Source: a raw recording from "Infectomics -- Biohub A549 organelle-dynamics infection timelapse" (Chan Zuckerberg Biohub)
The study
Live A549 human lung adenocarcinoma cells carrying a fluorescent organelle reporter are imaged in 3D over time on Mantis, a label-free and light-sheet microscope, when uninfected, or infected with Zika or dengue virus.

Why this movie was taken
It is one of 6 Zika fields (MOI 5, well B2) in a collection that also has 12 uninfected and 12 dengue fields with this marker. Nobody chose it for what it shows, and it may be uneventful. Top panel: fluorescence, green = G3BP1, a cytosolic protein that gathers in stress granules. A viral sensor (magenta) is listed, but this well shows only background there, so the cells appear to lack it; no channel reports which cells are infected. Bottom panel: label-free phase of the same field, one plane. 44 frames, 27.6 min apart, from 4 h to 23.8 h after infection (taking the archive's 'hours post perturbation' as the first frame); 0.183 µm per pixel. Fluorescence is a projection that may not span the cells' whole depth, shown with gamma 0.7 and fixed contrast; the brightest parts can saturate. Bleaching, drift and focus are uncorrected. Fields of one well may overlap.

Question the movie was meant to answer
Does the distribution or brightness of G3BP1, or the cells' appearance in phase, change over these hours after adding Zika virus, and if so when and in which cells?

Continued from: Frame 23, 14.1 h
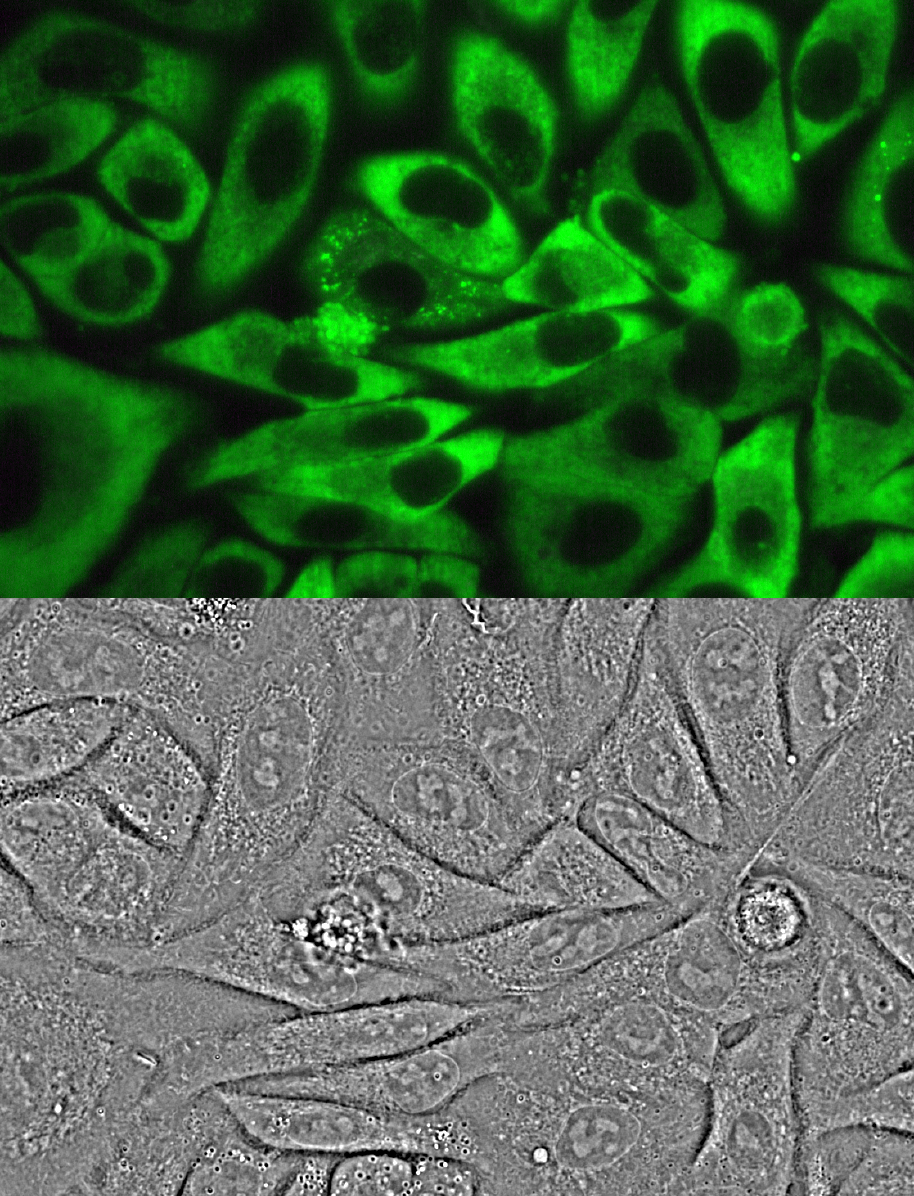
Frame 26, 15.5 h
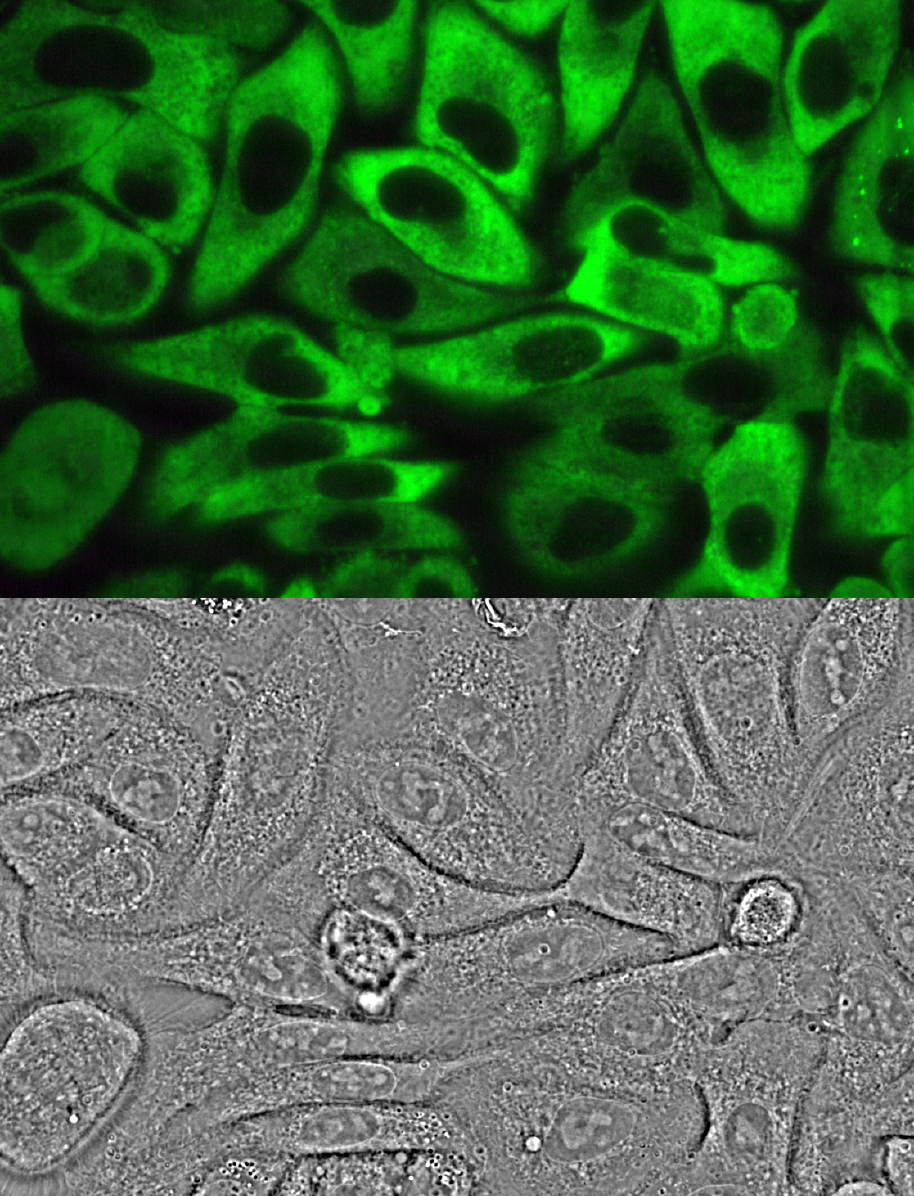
The dim middle cell dissolves its puncta and returns to smooth G3BP1. They remain numerous at 14.6 h, thin out by 15.1 h and are gone by 15.5 h, while the cell stays spread with a clear nucleus. This reversible episode, about 1.5 to 2 h long, fits stress granules that disassemble when eIF2α is dephosphorylated and translation resumes, although neither step is measured. Hepatitis C virus, a relative of Zika, can make granules come and go through PKR and the phosphatase cofactor GADD34, but infection here remains unproven. The right-edge cell keeps its few puncta.

The very large cell has probably entered mitosis. Still spread at 14.6 h, it retracts by 15.1 h and is a smooth, compact oval by 15.5 h. G3BP1 fills its former nuclear space except for faint darker bands, possibly chromosomes, while phase shows probable retraction fibres.

The blebbed mass swells into fewer, larger vesicles, then compacts into a ball with one prominent bleb, leaving death likely but unconfirmed. The ringed cell stays round.

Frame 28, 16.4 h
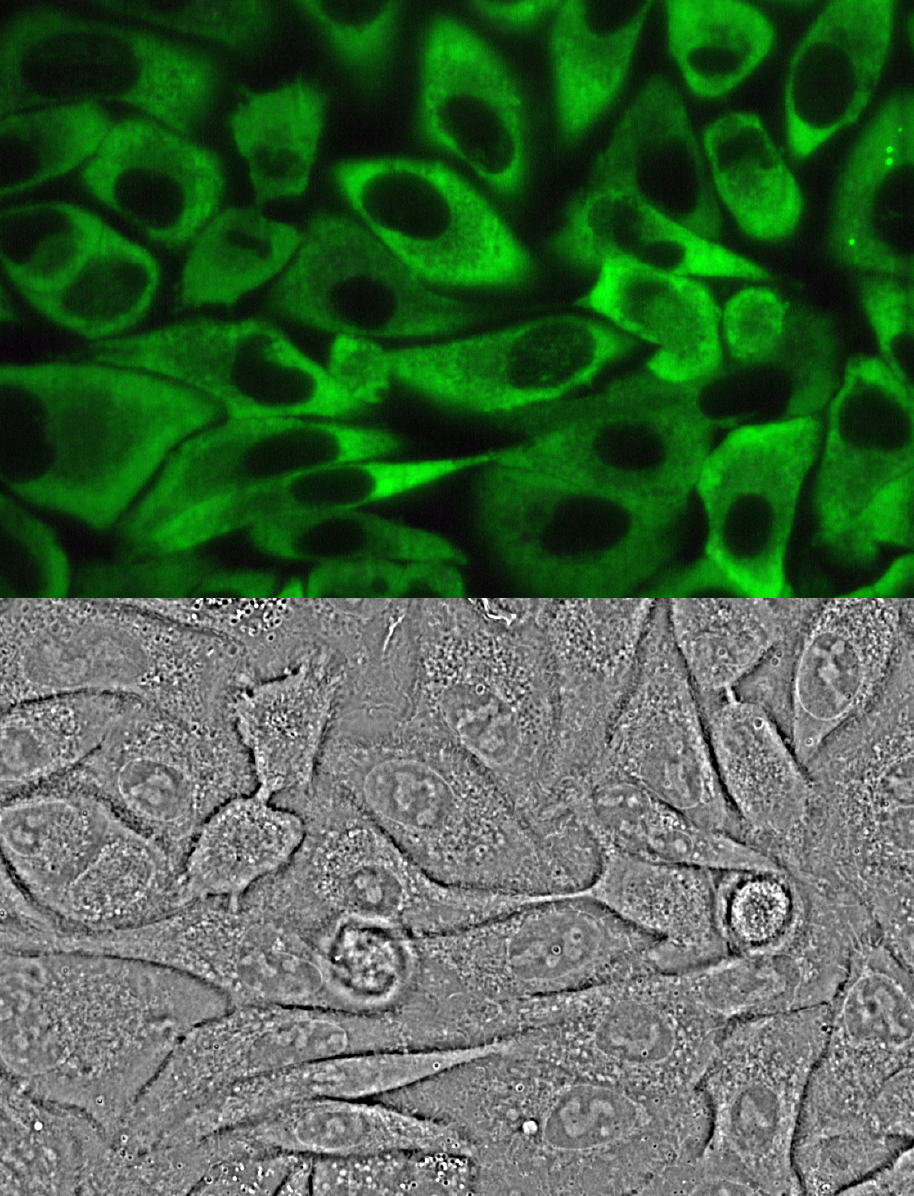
Two spread cells go from interphase to two daughters each within about an hour, so cells still proliferate at 16 h. Both are rounded at 16.0 h, with retraction fibres in phase and G3BP1 filling the former nuclear space around a single dark central band, as in metaphase. By 16.4 h each has two daughters joined by a thin bridge, probably awaiting abscission. The right-hand daughters exclude G3BP1 from larger dark regions than the left-hand pair, whose ragged edges are still regaining adhesion, so the right-hand cell was probably slightly ahead.

The very large cell has probably divided as well. The mitotic oval seen at 15.5 h, whose two dark bands fit separated chromosome sets, is replaced by 16.0 h by a broad, flat cell with a nucleus and a second, curved cell beside it across a clear boundary. Respreading this wide within one interval is fast, and the cleavage itself was not captured.

The dim middle cell keeps smooth G3BP1, so its granules have not returned; the right-edge cell retains a few puncta. The blebbed mass loses its prominent bleb, and the ringed cell stays round.

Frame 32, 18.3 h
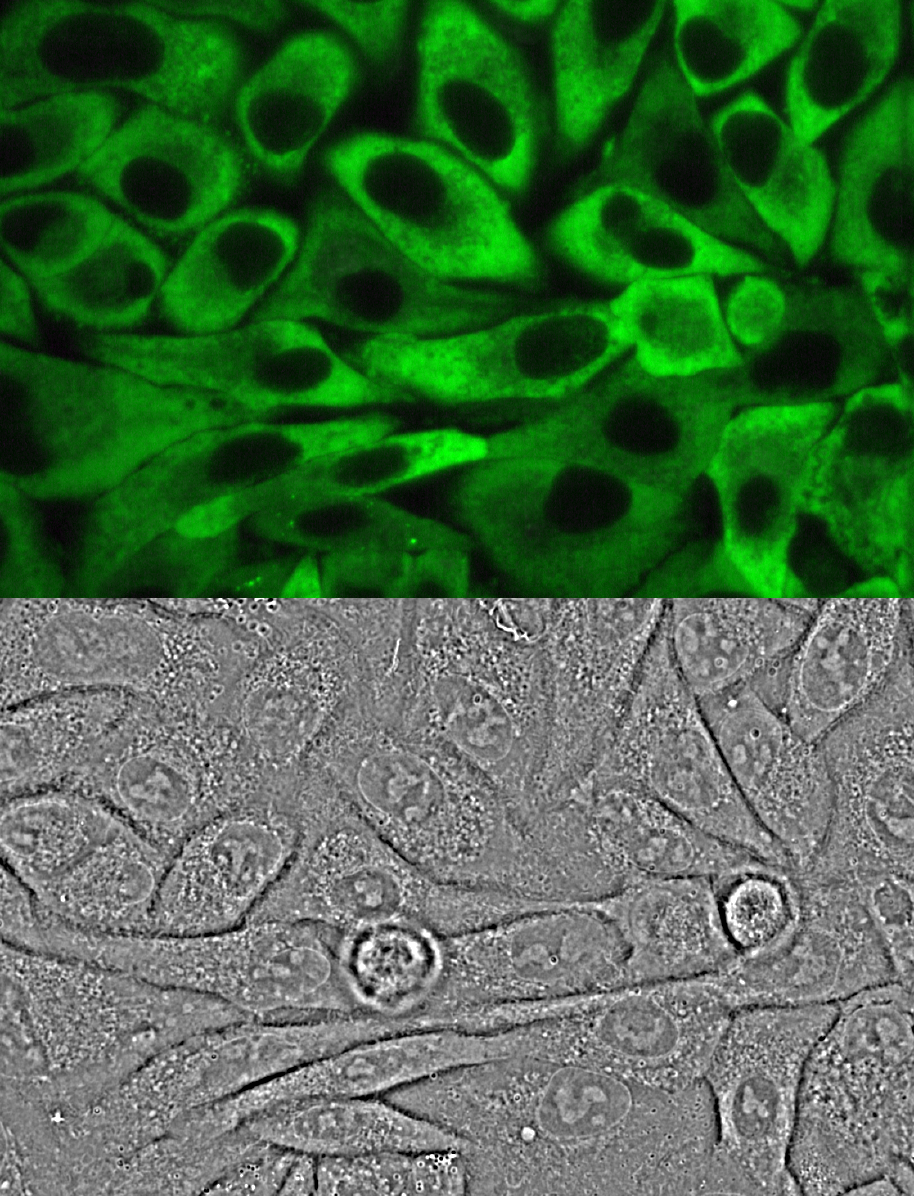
The four recent daughters complete their return to interphase. The left-hand pair regain sharp nuclear exclusion by 16.9 h while still joined by a bridge; phase no longer shows it by 17.8 h, consistent with abscission. They lose their ragged edges and spread into smooth ovals as the right-hand pair respread too.

A different dim cell, at the lower edge, begins a candidate stress granule response. Its smooth G3BP1 forms many puncta at 17.8 h, and several remain at 18.3 h while it stays spread. By 18.3 h puncta also appear in the cell just below it, probably its sister from the division at 8.1 to 8.6 h. Related cells may share a stress history or an infection, but neither is measured; translational arrest could explain both. The right-edge cell loses its long-lived puncta by 18.3 h, so those were reversible or moved out of view.

The blebbed mass no longer shows distinct G3BP1 signal from 16.9 h, though its ball persists in phase. Membrane rupture could release cytosolic protein, supporting death, but lifting beyond the projected depth remains possible. The ringed cell keeps its G3BP1.

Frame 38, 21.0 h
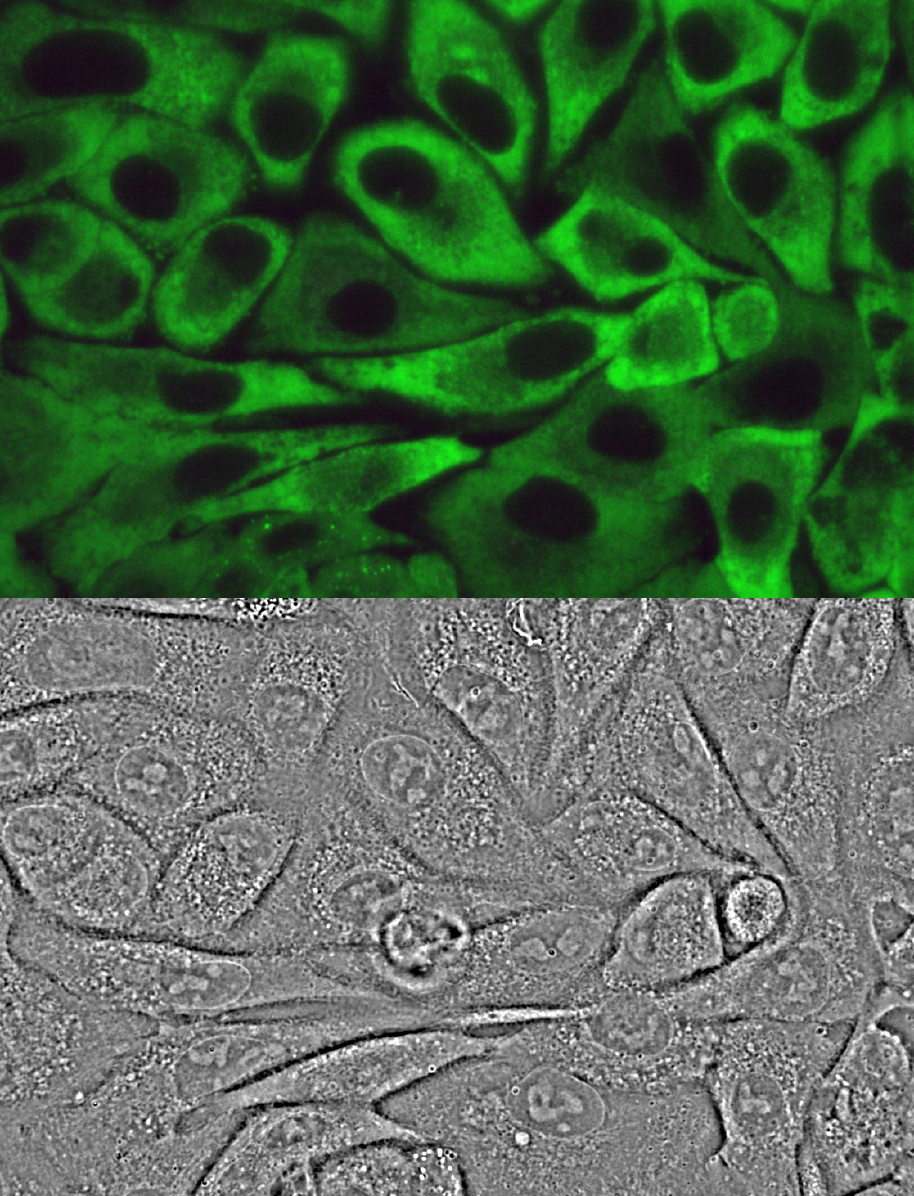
The dim lower-edge cell keeps G3BP1 in discrete puncta through 21.0 h, and it is not alone. Its probable sister just below stays punctate through the same hours, and a cell along the lower margin gains puncta by 21.0 h. The puncta vary in number, size and position, largest around 19.7 to 20.1 h, while the rest of the G3BP1 stays diffuse. This fits a partial stress granule response with repeated assembly and dissolution, spreading to a small neighbourhood; infection is unknown. The dim middle cell and most others stay smooth.

A second kind of change appears at the lower right edge, where a cell develops cavities that exclude G3BP1 and look dark and smooth in phase from about 19.2 h. They could be swollen ER, endosomes or macropinosomes. The cell stays attached.

The detached ball in phase crumples from 19.2 h into a smaller, irregular remnant and regains no G3BP1 signal, strengthening the case for death with loss of cytosol.

Two bright cells contract from 20.6 h: the narrow, pointed one and the polygonal one beside the ringed cell. Nuclear exclusion weakens in the pointed cell, which may be entering mitosis, but cytoplasm over a tilted nucleus could look similar. The ringed cell remains rounded.

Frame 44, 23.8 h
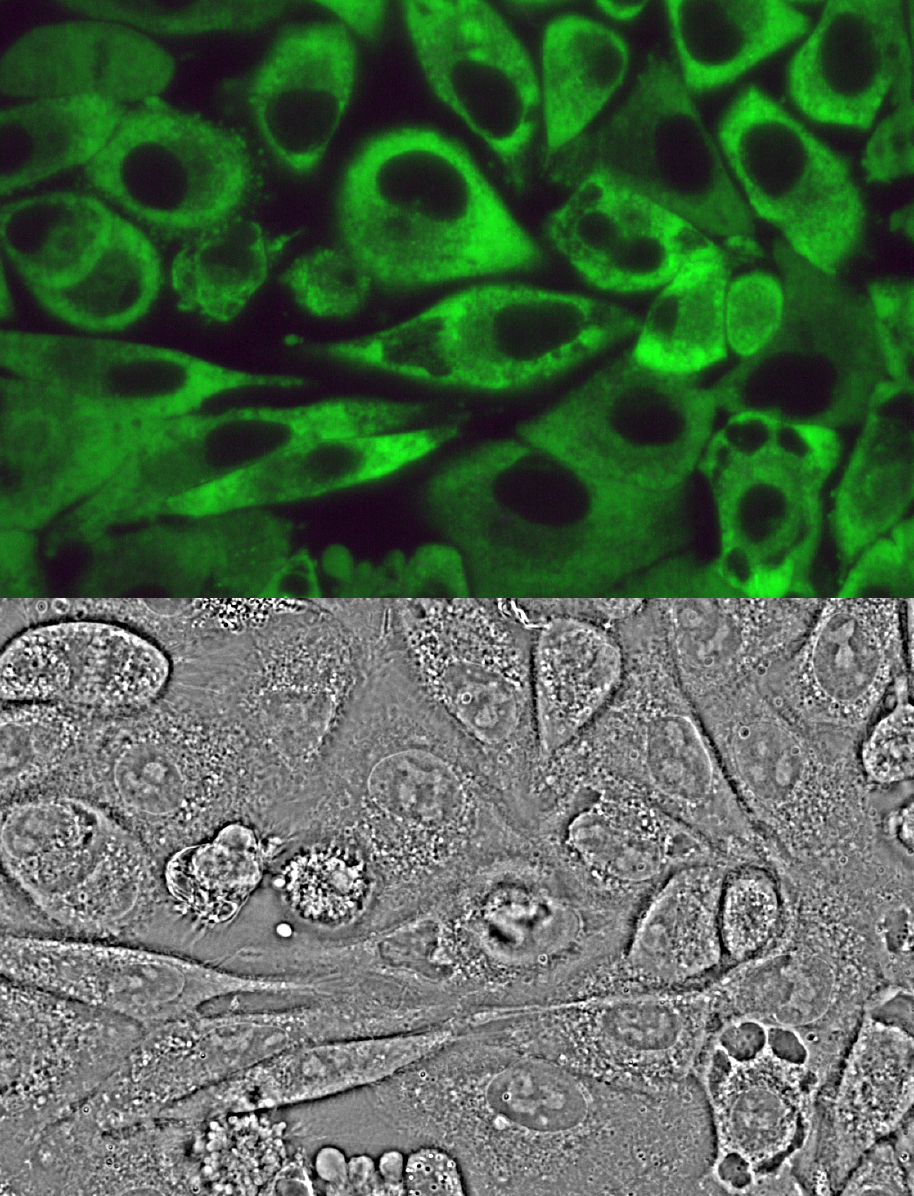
Cell collapse begins after about 20 h of mostly survival, and it takes cells with a history of G3BP1 puncta. The dim middle cell, smooth and spread at 22.4 h, is a heavily blebbed ball by 22.9 h. Its oval left-hand neighbour, a daughter born around 16.4 h whose cytoplasm had coarsened since 21.5 h, fills with puncta at 22.9 h and is blebbing by 23.3 h. The punctate lower-edge cell and its probable sister give way to a blebbed mass by 23.8 h, when the cell along the lower margin also extrudes large blebs. This speed and shape fit apoptosis, in which caspases activate ROCK and actomyosin contraction drives blebbing. Yet the right-edge cell, punctate earlier, stays attached and rounds smoothly at 22.9 to 23.3 h, probably in mitosis, so puncta need not precede collapse.

A cell at lower right stays attached while large vacuoles excluding G3BP1 grow from 22.4 h; two bright central cells gain smaller ones. Zika can cause ER-derived vacuolation and paraptosis-like death [PMC6971992], but the vacuoles' origin is unknown.

Proliferation continues beside the damage. A cell at the upper margin rounds at 22.4 h around a dark plate and has re-formed a nucleus, as a smaller cell, by 23.3 h. The upper-left cell has rounded by 23.8 h with a dark central band, as in metaphase. The pointed cell regains a clear nucleus without dividing, so mitotic entry there is unlikely.

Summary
G3BP1 normally stays dispersed in the cytosol. When translation initiation stalls, it can condense with released mRNAs into stress granules. Here it stayed diffuse and outside the nucleus in most A549 cells throughout, while they migrated, reshaped and divided. Divisions ran from 5.4 h to the last hours, with a cell at the upper margin re-forming a nucleus by 23.3 h and another in probable metaphase at 23.8 h. At mitosis G3BP1 filled the former nuclear space, and daughters excluded it again once nuclear envelopes had probably re-formed.

A minority broke the pattern. The cell with the folded nucleus had puncta briefly at 11.4 h and detached by 13.7 h. A dim middle cell formed many puncta at 13.7 h and cleared them by 15.5 h, consistent with reversible stress granules. A dim lower-edge cell had fluctuating puncta from 17.8 h, joined by its probable sister at 18.3 h and a lower-margin cell at 21.0 h. One detached, blebbed mass, probably the folded-nucleus cell, was seen from 13.7 h, lost distinct G3BP1 signal at 16.9 h and later crumpled, so it probably died. From 22.9 to 23.8 h, the middle cell, the lower-edge pair and a newly punctate oval neighbour collapsed into blebs, resembling apoptosis, while another cell developed large vacuoles but stayed attached.

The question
The movie answers this partly. G3BP1 distribution changes in a minority of cells: the folded-nucleus cell (11.4 h), the dim middle cell (13.7 to 15.1 h), the right-edge cell (13.7 to about 17.8 h), the lower-edge cell and its probable sister (from 17.8 and 18.3 h), the lower-margin cell (21.0 to 22.4 h) and the oval neighbour (22.9 h). Phase appearance changes most after 22.4 h, with blebbing collapse and vacuolation, though a lower-right neighbour shows cavities from about 19.2 h. Median G3BP1 brightness shows no steady trend beyond what focus and cell cover could cause, and it drifts either way in other fields.

Comparison fields support a link to the infected well. The densest group of G3BP1 puncta within a 13 µm radius never exceeded 6 in two uninfected fields over the same hours. It reached 14 here at 13.7 h, and in three other Zika fields it first exceeded 6 between 14.6 and 16.9 h and later reached 23 to 39. These are fields of one well per condition and may overlap, so they are not independent replicates, and no channel says which cells are infected. Granules in only a minority fit other work: in Zika-infected Huh7 cells about 10% had stress granules at 24 h [PMC6613768], and Zika NS2B promotes eIF2α dephosphorylation [PMC11236161].

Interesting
1. Most cells with G3BP1 puncta later blebbed, collapsed or detached, the middle cell about 8 h after its puncta cleared, but the right-edge cell stayed attached and probably entered mitosis at about 23 h. Shared stress could cause both, or the timing could be chance. Confidence is moderate in the sequence, low in a causal link. Track many cells with a caspase reporter and compare PKR-knockout cells; confirm granules by staining eIF3 or poly(A) RNA.

2. The lower-right cell filled with vacuoles excluding G3BP1 from 22.4 h, its neighbour had cavities from about 19.2 h, and two bright central cells had smaller spaces by 23.8 h. This could be Zika-induced ER swelling, or endosomal or macropinosome swelling. Confidence is high in vacuolation, low in origin. Use ER and endosome markers with NS3 or E staining.

3. Puncta appeared within about half an hour of each other in two neighbours that are probably sisters from a division at 8.1 to 8.6 h. They may have inherited a shared infection or stress, or simply share a local environment. Confidence is moderate in kinship, low in cause. Track lineages with a viral RNA reporter and compare sisters with unrelated neighbours.

4. The lower ringed cell alternated between blebbed and smoother states but stayed rounded, with G3BP1 retained, through the last frame. It may be viable but unable to rebuild adhesions, or arrested in early death. Confidence is moderate. Test with membrane-integrity dye, caspase and integrin reporters, and ROCK inhibition.

